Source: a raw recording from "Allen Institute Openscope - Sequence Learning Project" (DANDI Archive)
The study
Head-fixed mice on a running wheel passively watch three 2 s natural movie clips (A, B, C) while two-photon imaging records four visual cortical areas at two depths each. Training sessions repeat A-B-C for 50 min, then give 20 min of random order. The study asks whether cortical neurons come to predict a learned sequence, and whether this is common to several areas.

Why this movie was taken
It is one of many recordings, not chosen for what it shows. Awake female mouse 688425 (146 days; Cux2-CreERT2;Camk2a-tTA;Ai93), posteromedial visual cortex (PM), 175 µm deep, 58 min into a session, in the random-order part after 500 A-B-C repeats; one earlier training session is on record. GCaMP6f in upper-layer excitatory neurons brightens when a cell fires. Left: fluorescence. Right: dF/F against each pixel's median in this clip, 0% (black) to +72% (white), more smoothed. 142 frames, 0 to 59.32 s, about 0.42 s apart, each averaging 4 raw frames, so brief events are blurred. Pixels 1.2 µm. Flickering speckle is noise. Motion-corrected by the authors; bleaching uncorrected. A new clip or grey screen starts every 2 s (grey 0.8, C 2.8, A 4.8, 6.8 and 8.8 s, and so on). Mean running speed per 3 s ranges from 3 to 33 cm/s.

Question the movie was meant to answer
Which cells change brightness, when, and does this relate to clip, grey screen or running?

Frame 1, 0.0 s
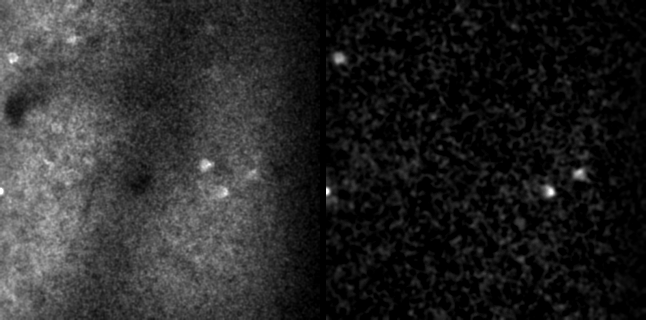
The tissue is layer 2/3 of PM, a higher visual area that gets much of its drive from primary visual cortex. Its excitatory neurons integrate that input with local recurrent, inhibitory and running- or arousal-related signals. When one fires, calcium enters through voltage-gated channels and binds GCaMP6f, which brightens quickly and fades over some hundreds of milliseconds, so each flash reports recent spikes, most reliably bursts. After 500 A-B-C repeats, random order tests whether cells follow the current image, the learned expectation or the animal's running.

Firing is sparse at this moment. Only four cell bodies stand clearly above their own medians: one near the upper left, one cut by the left edge, and two neighbours right of centre. The upper-left cell shows a bright rim around a darker centre, as expected for an indicator kept out of the nucleus. A third cell beside the active pair is bright in fluorescence but absent from dF/F, so it is near its usual level, probably from strong expression or raised resting calcium. The diffuse glow is mostly neuropil, and the dark patches are probably blood vessels or their shadows. Most neurons are too dim to resolve, hence quiet or weakly labelled. One frame cannot link these four cells to a stimulus or to running.

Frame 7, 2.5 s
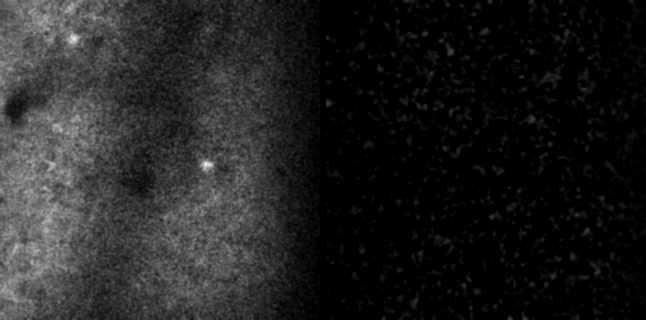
The local network moves from scattered firing to near silence as clip B gives way to grey at 0.8 s. The four cells seen earlier had stopped bursting or nearly so: the upper-left one is back at baseline by 0.4 s, and the left-edge cell and the right-hand pair fade over about a second, roughly as expected while calcium is cleared and GCaMP6f releases it. Other cells take brief turns, with weak somata and a diffuse glow on the left at 0.4 s, late in B, then two lower-left cells and one at the top edge near grey onset. By 2.1 s almost none remain.

The background dF/F also darkens, so neuropil, which pools many axons and dendrites, falls too. That is too fast for bleaching and fits loss of visual drive. The mouse averaged 30 cm/s over these 3 s, so a long stop is unlikely, but a short slowing or a fall in arousal could contribute, and one grey period cannot exclude that. The persistently bright cell stays lit without a dF/F signal, supporting high resting fluorescence rather than bursting.

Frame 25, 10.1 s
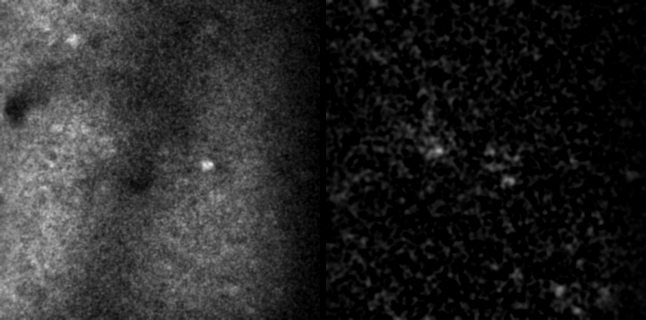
The network leaves its near silence once clip C starts at 2.8 s, but sparsely and with a changing cast. One second into C, a right-side cell and two at the bottom edge flash, and at 4.2 s a lower-left cell gives the strongest somatic signal since the start. By 5.0 s these have faded or nearly so, and others are bright near the upper left, the upper right and below the persistently bright cell. This is only 0.2 s after A begins, and the upper-left cell was already lit at 4.6 s, so much of that calcium probably dates from late C.

Neuropil rises with C too, which fits returning visual drive, yet during the first A (6.3 s) it and the somata fall almost as low as in grey. That weakens loss of visual drive as the sole cause of the earlier quiet, unless A drives this field weakly.

The repeats of A differ. As the first ends, a lower-left cell flashes. In the second, a left-side cell with a dark nucleus lights up, dims and is lit again 1.2 s later, so it fired more than once. Late in the third, weak somata and local glow appear near the centre. Running slowed from 33 to 25 and then about 5 cm/s over these seconds, so state, or adaptation to the repeats, could explain the differences.

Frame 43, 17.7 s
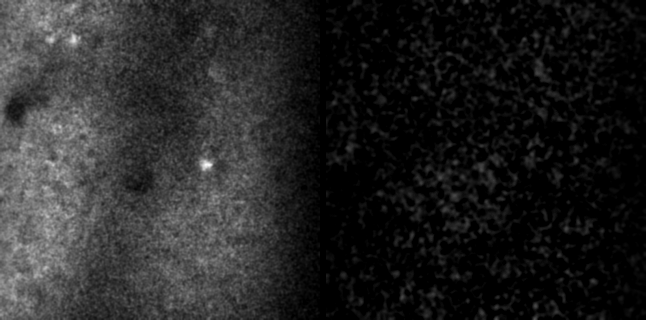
PM's layer 2/3 network passes from a brief burst of coactive cells into deep quiet during grey. A cell right of centre is already bright at 10.5 s, as A ends, and one left of centre rises by 10.9 s, about when grey begins (10.8 s). At 11.4 s the latter fires strongly, with the cell below it and a lower-central one, so removing the image probably excites some cells. By 12.6 s the left pair is still bright; its weaker member re-brightens then and the lower-central cell did so at 12.2 s, which requires further spikes.

Clip C (12.8 s) brings back cells from the first C in much the same order: lower-left-corner, right-edge and lower-left cells 0.7 to 1.5 s in, then the upper-left cell from 14.7 s. Such recurrence fits drive by successive clip features.

In the next grey (14.8 s) the upper-left signal clears and neuropil darkens almost everywhere; by 16.4 s no soma stands out. At 17.7 s, 0.9 s into a second grey, faint diffuse signal returns near the centre without clear somata, so its source is not a new image. Running averaged 23 to 25 cm/s from 12 to 18 s, so the quiet was not a stop; loss of visual drive is the likelier cause.

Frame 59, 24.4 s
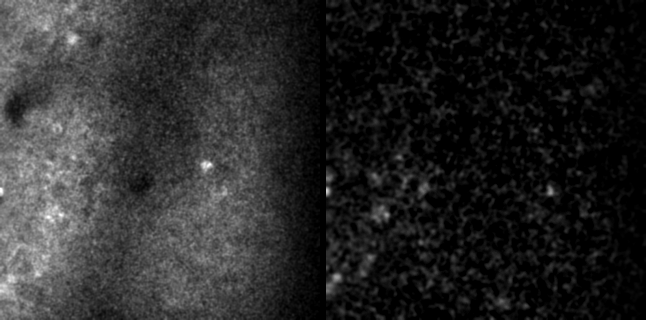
PM's layer 2/3 network stays mostly quiet, with cells firing one at a time, until clip B makes several active together. The diffuse rise lasts to about 19.4 s, into clip A, then neuropil fades and is very low at 21.0 s, just into another grey. Even then a lower-left cell with a bright rim around a dark nucleus lights up, and at 21.5 s one left of centre fires more strongly, so grey does not silence every cell.

A lower-central cell flashes at 22.7 s, as B begins; averaging cannot place its first spikes before or after the change. At 24.0 s, 1.2 s into B, the two cells beside the persistently bright one fire, the lower one strongly, with two left-edge cells. The pair and one of the left-edge cells were lit at 0.0 s, also 1.2 s into B, so a feature of that clip probably drives them. By 24.4 s they have dimmed, and several lower-left somata and the neuropil around them brighten, as on the left late in the first B. Shared visual or local recurrent input probably drives this group. Running averaged 26 to 28 cm/s both before and during the rise, so a change of speed is an unlikely cause.

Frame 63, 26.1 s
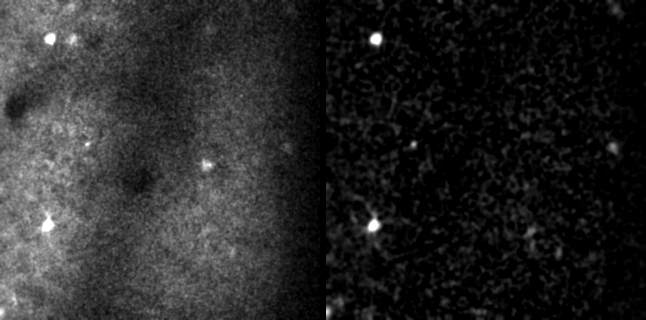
PM's layer 2/3 network drops out of its shared lower-left activity and returns to sparse, one-cell-at-a-time firing as clip C begins at 24.8 s. The lower-left group dims by 24.8 s and is largely gone by 25.2 s, so its common input was brief. Different neurons then flash in turn: one near the bottom left at 24.8 s, one above and right of it at 25.2 s, each fading by the next frame, then the lower-left-corner cell at 25.7 s, as a right-edge cell appears and persists weakly. The last two fired 0.7 to 1.1 s into both earlier Cs, so they follow the clip.

Two cells now fire strongly. The upper-left one lights at about the change, peaks at 25.2 s, dims, then brightens again, which requires renewed firing; in earlier Cs it was lit only near the end, so its early bout is not fixed to C. The lower-left one jumps from near baseline within 0.4 s, 1.3 s into C as before, and a short stalk lights with it, probably a proximal dendrite loaded with calcium by backpropagating spikes.

Neuropil stays above its grey levels without rising further, so selective drive to individual cells fits better than a general arousal-driven rise.

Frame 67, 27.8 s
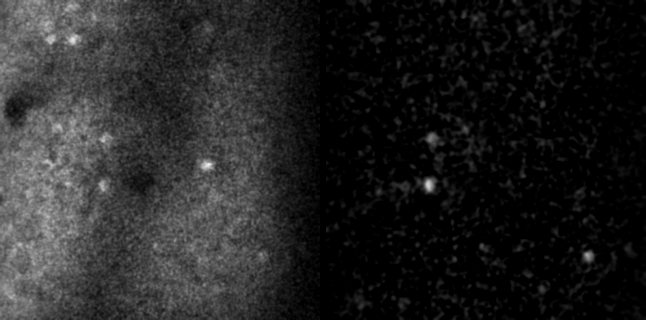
PM's layer 2/3 network clears one set of active cells as grey replaces clip C, passes through a brief lull, then recruits a different small set. The lower-left cell is already dimming at 26.5 s, before grey begins at 26.8 s, so that change did not end its burst. The upper-left cell stays very bright at 26.5 s, as in late C before, suggesting later or stronger firing. Both are faint by 26.9 s and near baseline by 27.3 s, as expected once spiking stops and calcium is cleared. Neuropil falls over the same frames, again fitting loss of visual drive.

Two cells left of centre then light up between 27.3 and 27.8 s, the lower one more strongly. A lower-right cell, faint at 27.3 s, brightens too. The screen is grey, so no clip feature can drive them, and their rise 0.5 to 1 s after the change is slow for a direct response to image removal. The same pair fired together in the grey at 11.4 s, which suggests cells released when the image goes, through disinhibition or internal drive. Elsewhere dF/F stays low, apart from a slight glow beside the upper cell, so recruitment remains selective.

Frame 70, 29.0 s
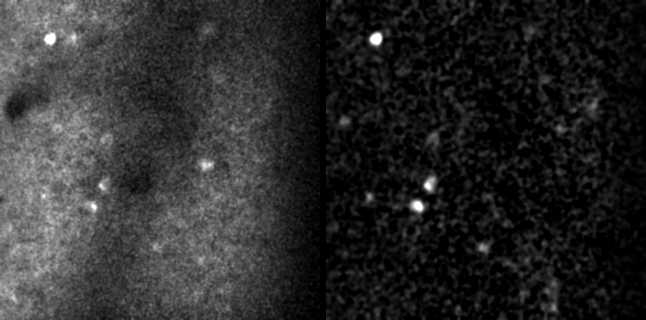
PM's layer 2/3 network passes activity from the pair left of centre to other cells as grey gives way to clip C at 28.8 s. The pair becomes active together but does not stay matched. The upper cell peaks at 28.2 s and has fallen to about a third of that by 29.0 s, consistent with a short burst followed by calcium clearance. The lower one brightens through 28.6 s and is only slightly dimmer at 29.0 s, so it must have kept spiking. They may share an input, but their tuning, inhibition or later inputs probably differ.

The lower-right cell fades by 28.2 s, and an upper-right cell flashes at 28.6 s, late in grey as at 18.5 s. The upper-left cell is faintly lit at 28.6 s and very bright at 29.0 s; averaging cannot say whether it began just before or with C. A cell just below the pair appears only at 29.0 s. It also flashed early in C at 25.2 s, so a response to the clip's opening fits. Background dF/F rises clearly at 29.0 s. Running averages only 3 cm/s over 27 to 30 s, so visual drive is a better explanation than locomotion.

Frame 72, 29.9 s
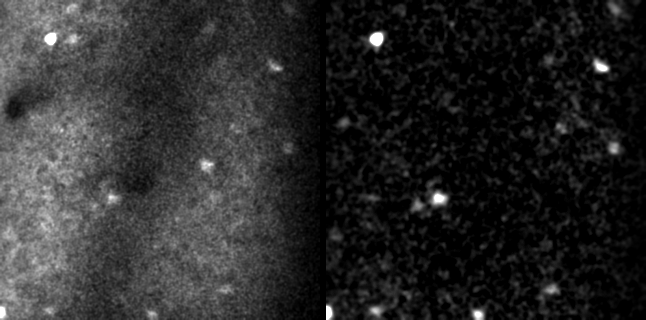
PM's layer 2/3 network recruits its most widespread set of cells so far, about 0.6 to 1.1 s into the clip C that began at 28.8 s. By 29.4 s, several bottom-edge cells, a lower-left cell and a ring-shaped soma right of centre have joined. The last two then fade, while two right-side cells, faint at 29.4 s, strengthen by 29.9 s. The corner and a bottom-edge cell, and one of the right-side cells, have flashed near this delay in earlier Cs. Such repeatable, staggered timing fits neurons tuned to different moments of the clip better than one onset volley.

Left of centre, three close neighbours take overlapping turns. The pair's lower member dims first. The cell below it stays very bright at 29.4 s, then falls sharply as calcium clears, while a third beside them goes from barely detectable to strong. This could be local excitation or merely different tuning.

The upper-left cell stays very bright throughout, so it probably keeps spiking. Neuropil peaks at 29.4 s and has eased by 29.9 s but is still high. The mouse is almost stationary (3 cm/s on average), so running cannot be the main source of this recruitment.

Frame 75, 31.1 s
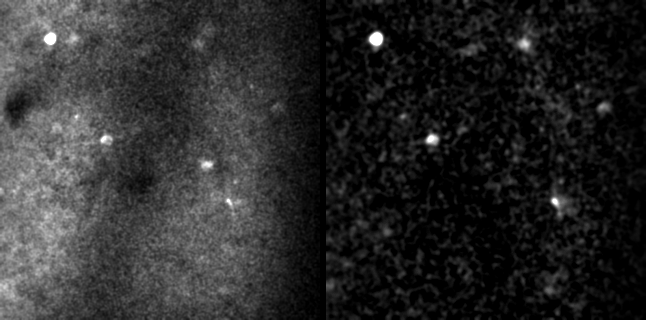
PM's layer 2/3 network lets most of its widespread activity die away before clip C gives way to A at 30.8 s, then recruits a new small set just after. The upper-right, right-side, bottom-edge and third left-of-centre cells fade through 30.3 s and are weak or at baseline by 30.7 s, so their firing ended within the clip. Two cells, one central and one to its right, are active together at 30.3 and 30.7 s, then nearly gone by 31.1 s; the right-hand one is the ring-shaped soma lit at 29.4 s, so it fired in two bouts within this C.

By 31.1 s a cell higher left of centre is strong, and one near the top and one at the right are weaker. Below the persistently bright cell, a compact spot with a thin tail lights up, probably a dendrite of an out-of-plane neuron. Background dF/F rises slightly too, so this fits a visual onset response.

The upper-left cell stays very bright throughout. It has been lit late in every C so far, but here it was bright from the start of C and outlasts it. It previously cleared within about 0.8 s, so it is probably still spiking. With speed at 3 to 4 cm/s, internal drive is a likelier addition than running.

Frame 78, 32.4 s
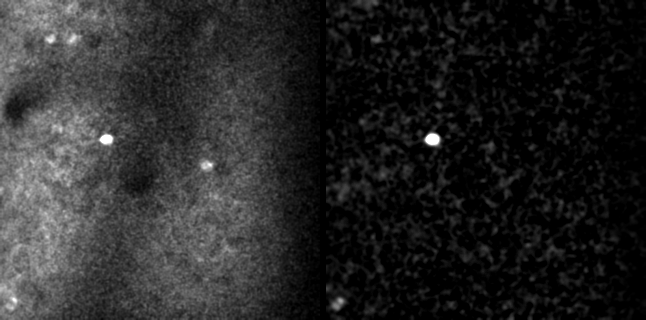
PM's layer 2/3 network narrows to one strongly active neuron during the clip A that began at 30.8 s. The cell higher left of centre rises between 31.1 and 31.6 s and stays very bright through 32.4 s. Over the same period the upper-left cell fades to a weak remnant, so calcium left over from one burst is unlikely to explain this plateau; continued spiking is more plausible. It is the upper member of the pair active in grey at 28.2 s, and it showed no comparable response in four earlier As, so sustained tuning to A is a poor explanation. Running is slow (4 cm/s), which leaves recurrent or internal drive.

The upper-left cell's long activity ends during A. Visual suppression or loss of an internal drive could explain that, and one occurrence cannot separate them.

The other cells seen at 31.1 s fade, the compact dendrite-like spot among them. A lower-left-edge cell peaks at 31.6 s; the field does not shift measurably, so the flash is probably real firing. A ring-shaped lower-left soma appears by 32.4 s, late in A as it did in the first A at 6.7 s. Background dF/F slips back, so the earlier slight rise was brief.

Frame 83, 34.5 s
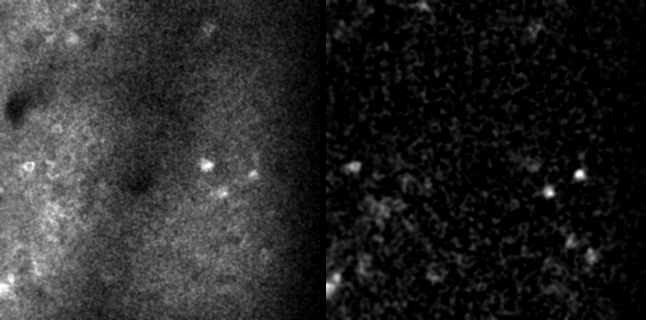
PM's layer 2/3 network ends its one-cell dominance and recruits a new staggered set during the clip B that began at 32.8 s. The cell higher left of centre stays strong to 33.2 s, then falls steeply and is near baseline by 34.1 s. It therefore outlasts A slightly, through residual calcium or a few later spikes.

The cell right of centre jumps from baseline at 32.8 s and clears by about 34 s; averaging cannot tell whether it fired just before or after the change, though it was also bright as A ended at 10.5 s. A tiny spot on the left, brightest at 33.7 s, is probably a dendrite.

The two cells beside the persistently bright one, faint at 33.7 s, are strong by 34.1 s, 1.3 s into B, with left-edge cells. This is the third B in which they fire near that delay, strong evidence for a feature of this clip. The persistently bright cell itself rises by about 25%, so it probably also spikes, its high baseline shrinking the dF/F. By 34.5 s a left-side and a lower-left-edge cell join, with patchy lower-left neuropil, as late in the B at 24.4 s. With speed at 4 to 6 cm/s, against 28 then, visual drive explains the repeat better than running.

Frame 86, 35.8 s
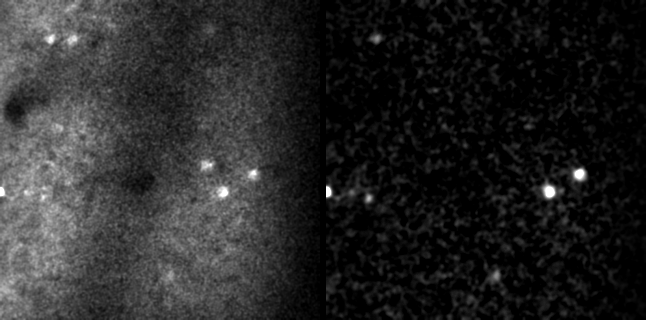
PM's layer 2/3 network restarts its response as clip B is shown a second time in a row, from 34.8 s: most of the active cast changes, but the two cells beside the persistently bright one come back together. Both dim by 34.9 s, then brighten at 35.3 s and are very bright by 35.8 s, 1.0 s into the repeat, so they must have fired again. Rising and falling in step strengthens the case for shared input, and their return with the same clip for drive by one of its features; the dip is probably just the interval before that feature recurs. The persistently bright cell dims meanwhile, so it does not share the second bout.

Cells beside the central vessel shadow and near the bottom light at 34.9 s and soon fade. An upper-left cell peaks at 35.3 s and fades by 35.8 s; it was quiet in earlier Bs, so this is not a fixed onset response.

A left-edge cell and two small spots beside it become aligned, but the farther spot lit first and outlasts the middle one, so one shared dendrite is doubtful. Lower-left neuropil dims by 35.3 s: that regional drive was brief, and speed stayed near 6 cm/s.

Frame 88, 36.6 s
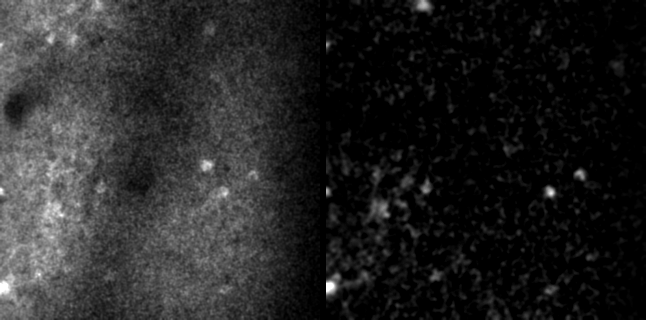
PM's layer 2/3 network closes several bouts late in the clip B that began at 34.8 s, while a regional rise returns at lower left. The two cells beside the persistently bright one stay very bright to 36.2 s, then dim together by 36.6 s, so their firing wanes before the next change. This continued matching adds to the case for shared input. The left-edge cell also holds to 36.2 s before fading, but the farther small spot has already dimmed, further weakening the one-dendrite reading.

By 36.6 s the lower-left-edge cell flares from faint to strong, weak somata and patchy neuropil brighten around it, including a thin process that is probably a dendrite, and a top-edge cell flashes. This set was last active together at 34.5 s. Both times fall about 1.7 to 1.8 s into B, and the lower-left glow at 24.4 s and on the left at 0.4 s came 1.6 s into B, so a late feature of that clip is a strong candidate. Running differed widely between these trials (about 30, 21 to 28, and 6 to 8 cm/s), so it is an unlikely common cause. Because neuropil elsewhere stays low, a uniform arousal rise is also unlikely.

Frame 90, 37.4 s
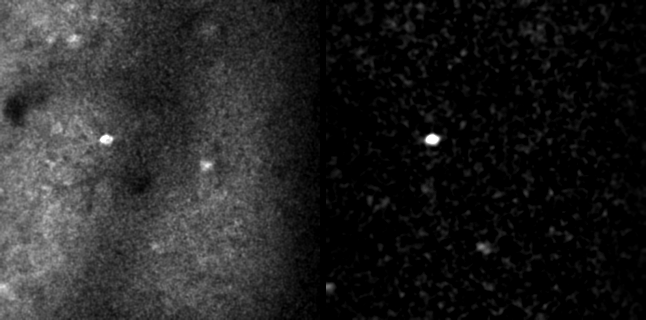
PM's layer 2/3 network swaps a regional rise for firing concentrated in one neuron as clip B gives way to grey at 36.8 s. The lower-left neuropil and weak somata largely fade by 37.0 s, so their shared input was again brief, ending near the change. The lower-left-edge cell is still bright then but faint by 37.4 s, while the top-edge cell and the pair beside the persistently bright cell also return toward baseline, as calcium clears after spiking stops.

One neuron left of centre, above the central vessel shadow, goes from baseline at 36.6 s to strong at 37.0 s and stronger at 37.4 s, so it probably kept spiking. It is the cell that dominated after 30.8 s and fired in grey at 11.4 and 28.2 s. Its timing now fits a response to removal of the image, though averaging could hide a slightly earlier start, and its long bout in A shows it does not need grey. A lower-central cell joins weakly and persists, as it did with the same neuron at 11.4 s.

Background dF/F stays low, as in earlier greys, while these cells rise: they may be released when visually driven inhibition falls, but inhibition is not seen here.

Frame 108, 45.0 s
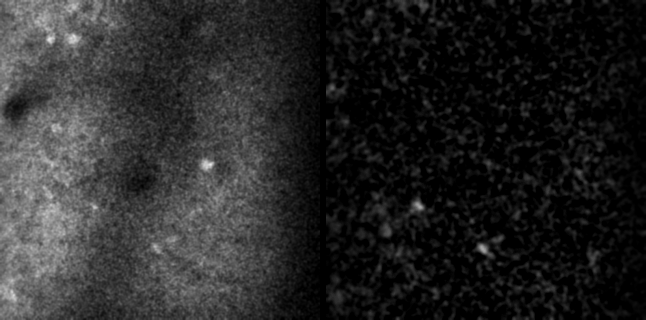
PM's layer 2/3 network keeps rotating its sparse active cast, and the recurring combinations now line up with the clips. In grey, the cell above the central vessel shadow stays strong to 38.3 s, when its neighbour below joins, and fades by 38.7 s. They were together in greys at 11.4 and 28.2 s, and an upper-right cell is lit again late in grey. Clip A (38.8 s) brings only weak or brief flashes, and at 40.0 s no soma clearly stands out.

Clip C (40.8 s) replays its sequence: the cell left of the lower-central one at 41.2 s, the lower-left-corner cell at 41.7 s and the upper-left cell by 42.5 s. The lower-central cell is lit at 41.2 s and again at 45.0 s, just into the next C, both times with that left neighbour, but it also fires in grey.

In B (42.8 s), the pair beside the persistently bright one and a left-edge cell fire at 43.8 s, 1.0 s in, and lower-left neuropil and a top-edge cell rise at 44.6 s. The pair has now fired in all five Bs.

The upper-left cell is bright from 42.5 to 43.8 s, beginning late in C and outlasting it while background dF/F is low. Clip drive plus carry-over explains that; running rises only from 8 to 15 cm/s.

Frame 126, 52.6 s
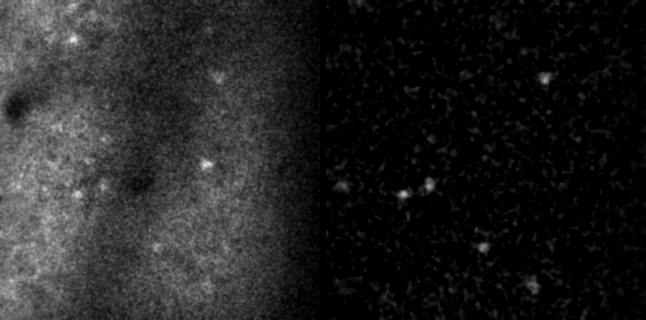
PM's layer 2/3 network finishes one more C sequence, falls nearly silent in grey, then fires together without a new image. After the early-C cells at 45.0 to 45.4 s, corner, right-side and lower-left cells follow and the upper-left cell peaks at 47.1 s. Three greys run from 46.8 to 52.8 s, and by 47.9 s almost nothing is lit.

Small groups then appear. The cell above the central vessel shadow and its neighbour below are active together at 48.8 s. At 50.9 to 51.3 s the former, the lower-central cell and then a cell left of the shadow become very bright, with a background rise. One grey has merely followed another at 50.8 s, so no visual onset can drive this synchrony; internal or state-related input is likelier. The neighbour is strongest again at 52.2 s, once its partner has faded, so their inputs only partly overlap.

The upper-left cell is back at baseline by 48.4 s, then fires separate bouts near 48.8 to 49.2 s and 50.1 to 50.5 s, showing that it also fires without a clip. An upper-right cell, lit in several earlier greys, builds from 50.1 s and persists to 52.6 s. Speed stays at 15 to 19 cm/s in 3 s means, so no clear running change accompanies these events.

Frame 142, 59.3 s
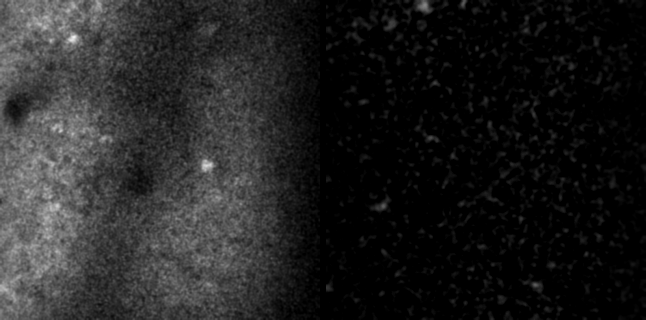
PM's layer 2/3 network falls quiet during clip A (52.8 s), then twice recruits the same small ensemble as B is shown twice in a row. By 53.9 s the upper-right, lower-central and left-of-centre cells have cleared. At 56.0 s, 1.2 s into B, the two cells beside the persistently bright one fire strongly with a bottom cell and a left-edge cell. They dim as a top-edge cell flares at 56.8 s and lower-left neuropil brightens, late in B. The second B (56.8 s) brings the group back by 57.6 to 58.1 s, with a second left-edge cell, and the lower-left and top-edge activity again at 58.5 to 58.9 s.

The pair has thus fired in all seven Bs and in no A, C or grey beyond residual calcium, which is the strongest evidence here for drive by one clip feature. The lower-left rise has followed it each time. A later feature, or input from the first cells, could produce that order.

The lower-central cell is dark 0.4 s into the second B and 0.5 s into the final grey, so it has no general onset response. Firing ends nearly silent in grey at 59.3 s although running averages 23 cm/s, again pointing to loss of visual drive.

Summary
PM's layer 2/3 network combines visual, recurrent, inhibitory and state-related input into sparse firing, which GCaMP6f reports as somatic flashes that outlast the spikes. A few cells were usually active, and the set changed within about a second, but not at random: each clip recalled its own cells in its own order. C lit a cell left of the lower-central one, then corner, right-side and lower-left cells at about 0.6 to 1.5 s, then an upper-left cell. B lit the pair beside the persistently bright cell with a left-edge cell at about 1.2 s, then lower-left cells and neuropil at about 1.7 s. A drove few cells reliably. Background fluorescence beyond 0.6 s into each stimulus averaged 2.5% below its median in grey, 0.7% below in A, and 1.5% and 1.9% above in B and C. Deep quiet came in grey (16.4, 21.0, 47.9 and 59.3 s); the widest recruitment came in C at 29.4 to 29.9 s.

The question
Largely answered for clips and grey. The pair fired in all seven B presentations (0.0, 24.0, 34.1, 35.8, 43.8, 56.0 and 58.1 s) and in no other stimulus beyond residual calcium. A right-side cell fired 0.7 to 1.1 s into all six Cs. The upper-left cell was lit late in all six Cs, with extra bouts elsewhere. Shuffling the clip labels did not reproduce the pair's or the right-side cell's locking. In a recording of the same field two days later these cells preferred the same clips, the pair less reliably. Brief, precisely timed episodes are also typical of V1 neurons watching repeated natural movies, with a size that drifts over weeks (PMC8397750).

Grey lowered overall activity, here and two days later, although a recording from another mouse's area AM showed no such drop. Running shows no clear link: speed and overall activity were, if anything, weakly opposed (3 s means, not significant), and the widest recruitment came at 3 cm/s. Faster changes in running, and arousal, cannot be judged. Prediction cannot be settled: the pair stayed dark the five times A was followed by something other than B, which gives no sign of an expected B, but the trials are few.

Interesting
First, within B the pair's firing was followed by a lower-left regional rise in all seven presentations, for example 24.0 then 24.4 s and 43.8 then 44.6 s. I am confident of the order. Successive clip features are the simplest cause; local propagation is possible. Scramble the frames of B, or stimulate the pair optogenetically in grey.

Second, some cells are active in grey. The cell above the central vessel shadow, its neighbour below and an upper-right cell fired in several greys, and the two less bright ones preferred grey again two days later. At 51.3 s cells fired together although one grey had only followed another, so an internal cause is likely. The strongest of them also fired through A (31.1 to 32.4 s), so the preference is not strict. Confidence is moderate. Record long grey periods with pupil size and speed at frame rate.

Third, the persistently bright cell stays bright even in quiet (59.3 s), with one clear rise of about 25% near 34 s, and was bright and nearly flat again two days later; a second such cell lies beside the upper-left neuron. They may have strong expression, high resting calcium or poor health. The brightness is certain, the cause is not. Check nuclear filling and use a calcium-independent marker or targeted electrical recording.

